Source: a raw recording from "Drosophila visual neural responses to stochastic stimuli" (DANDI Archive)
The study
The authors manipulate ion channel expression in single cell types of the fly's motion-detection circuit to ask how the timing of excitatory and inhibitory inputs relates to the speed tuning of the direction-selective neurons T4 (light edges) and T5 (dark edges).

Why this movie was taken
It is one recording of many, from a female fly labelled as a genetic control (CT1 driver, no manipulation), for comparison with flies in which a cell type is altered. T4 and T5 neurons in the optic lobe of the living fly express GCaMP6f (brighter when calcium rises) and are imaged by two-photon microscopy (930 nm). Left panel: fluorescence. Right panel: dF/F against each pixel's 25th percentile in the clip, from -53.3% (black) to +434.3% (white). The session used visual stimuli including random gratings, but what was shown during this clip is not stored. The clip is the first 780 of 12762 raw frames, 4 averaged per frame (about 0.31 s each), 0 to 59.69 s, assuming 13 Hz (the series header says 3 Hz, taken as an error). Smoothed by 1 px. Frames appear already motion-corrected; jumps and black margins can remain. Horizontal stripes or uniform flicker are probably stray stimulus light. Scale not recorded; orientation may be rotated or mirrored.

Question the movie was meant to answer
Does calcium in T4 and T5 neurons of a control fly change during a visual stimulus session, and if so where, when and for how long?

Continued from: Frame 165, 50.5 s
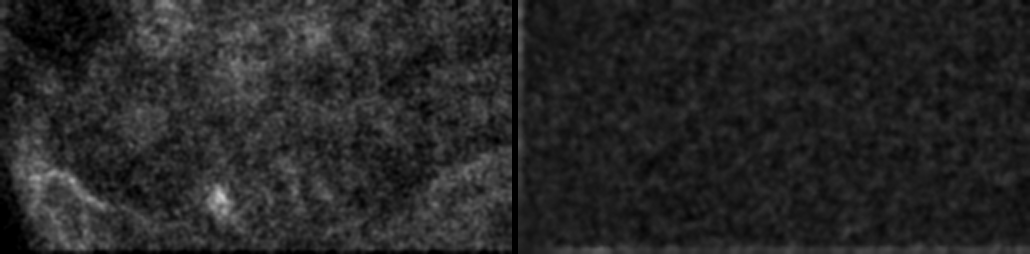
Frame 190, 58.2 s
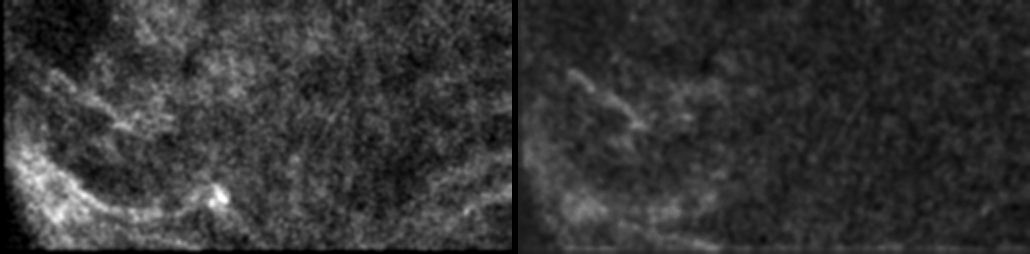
The T4/T5 population stays mostly at rest for more than six seconds, apart from two small local signals. The lumpy process beyond the wedge that led the second wave is weakly raised from 51.7 to 52.3 s, and one short profile at the far end brightens at 52.6 s, to about 105% above baseline, for a single frame. Neither spreads, so a few neurites probably received weak or local input.

A broader response then begins. The thin fibre with the lumpy end and the bands opposite rise first, at 57.2 s; the wedge follows from 57.5 s, and by 58.2 s it, the inner strand, the neuropil beside the marginal spot and a strand along the margin are about 80 to 90% above baseline, while the bands are already falling. This is the order seen from 8.3 to 9.8 s, bands and fibre before the wedge, so the same stimulus may have returned. Four other control recordings also respond at about 9 and 58 s, which supports a shared stimulus.

The fibre keeps the place and shape it had before, and the marginal spot moves by no more than about one recorded pixel, so real calcium entry is likelier than movement, though a small change of depth could add to the wedge's brightness.

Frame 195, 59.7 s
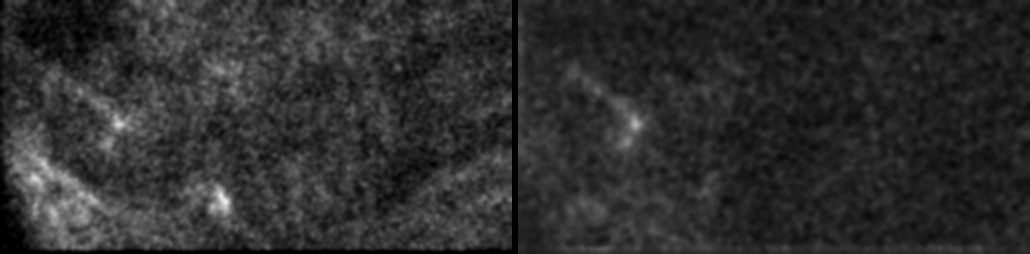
Wedge-side T4/T5 neurites reach the peak of a weak response, but no strong front develops before the clip ends. At 58.5 s the wedge peaks at about 100% above baseline, and dF/F forms an arc in the neuropil beyond it. The arc shifts slightly outward by 58.8 to 59.1 s, then fades without reaching the far end. At 59.7 s the wedge and inner strand are still about 45 to 50% above baseline, so calcium has not been fully cleared or input continues.

The fibre beyond the wedge dips between 58.5 and 59.1 s and brightens again at 59.4 to 59.7 s, most at its lumpy end. It made the same double rise at about 9 and 11.1 s, when its second rise came just before the first strong front. If the stimulus sequence repeats, another outward front could follow, but the clip ends here. The fibre returns to the same place and shape while the marginal spot stays put, so a second depolarization is likelier than focus drift.

A dark, round area ringed by label in the wedge is probably a cell body with GCaMP excluded from its nucleus. Overall, this control fly's T4/T5 calcium rises in brief, orderly episodes between long rests.

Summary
T4 and T5 neurons compare inputs from neighbouring columns so that each subtype responds best to one direction of motion. In other work, preferred-direction signals are enhanced and null-direction signals suppressed (PMC5582866). In this control fly, T4/T5 neurites rested near baseline for most of the minute, with brief calcium episodes. A response was already under way at 0 s, peaked at 0.3 s and was over by about 1.2 s. A weak rise of the bands, a fibre and the wedge at 8.3 to 10 s preceded a strong front at 11.4 to 13.2 s, which crossed from the wedge to the far end in two zones. A weaker front took the same direction from 22.5 to 25.2 s. At 32.3 s calcium began at the far end and spread inward, ending in a strong wedge response at 33.5 to 34.5 s. A weaker inward front followed at 44.6 to 46 s. From 57.2 s the bands, fibre and wedge responded again in the order seen at 8.3 s. Ordered recruitment fits moving features crossing retinotopic columns, and the rapid decay fits calcium clearance.

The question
Yes for calcium, indirectly for the stimulus. Calcium changes clearly in place and time: outward at 11.4 to 13.2 s and 22.5 to 25.2 s, inward at 32.3 to 34.5 s and 44.6 to 46 s. No stimulus record exists, but four other control recordings show episodes at nearly the same times (about 9, 12, 24, 34, 46 and 58 s), with the same reversal between the first and second pairs of fronts. A visual sequence locked to the recording is therefore much likelier than spontaneous activity. Local signals usually last under a second and whole episodes roughly 1 to 3 s, if 13 Hz is right. Part of the field is lost at 33.8 to 34.5 s, but landmarks in the rest stay aligned, so the wedge's brightening there is probably calcium; a depth change may have altered its size. T4 cannot be separated from T5, and one control cannot show an effect of manipulation.

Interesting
1. Two zones were active in parallel (11.7 to 12.9 s, 23.7 to 24.0 s, 32.6 to 33.2 s, 44.9 to 45.5 s). They may be linked compartments of the same columnar neurons or two retinotopic maps. Co-activity is fairly certain, its anatomy is not. Sparse labelling, separate T4 and T5 drivers and a recorded moving bar would distinguish these.

2. The fronts reversed after the second wave, and each direction had one strong and one weak front. Within the wedge too, the recruitment order at 33.5 to 34.2 s reversed that of 11.4 to 11.7 s. Opposite motion may have recruited other subtypes, and light and dark features might explain strong and weak. The reversal is fairly certain, its cause is a guess. Bright and dark bars moved both ways would test it.

3. A fibre with a lumpy end beyond the wedge brightened repeatedly in the same place (about 9, 11.1, 33, 34.8, 58 and 59.7 s), often with two maxima about 2 s apart. A different fibre was active at 22.8 to 23.1 s. It may be one neurite or small bundle with its own receptive field. Recurrence is fairly certain, its identity is not. Volumetric imaging with a calcium-insensitive red marker, plus receptive-field mapping, would test this.

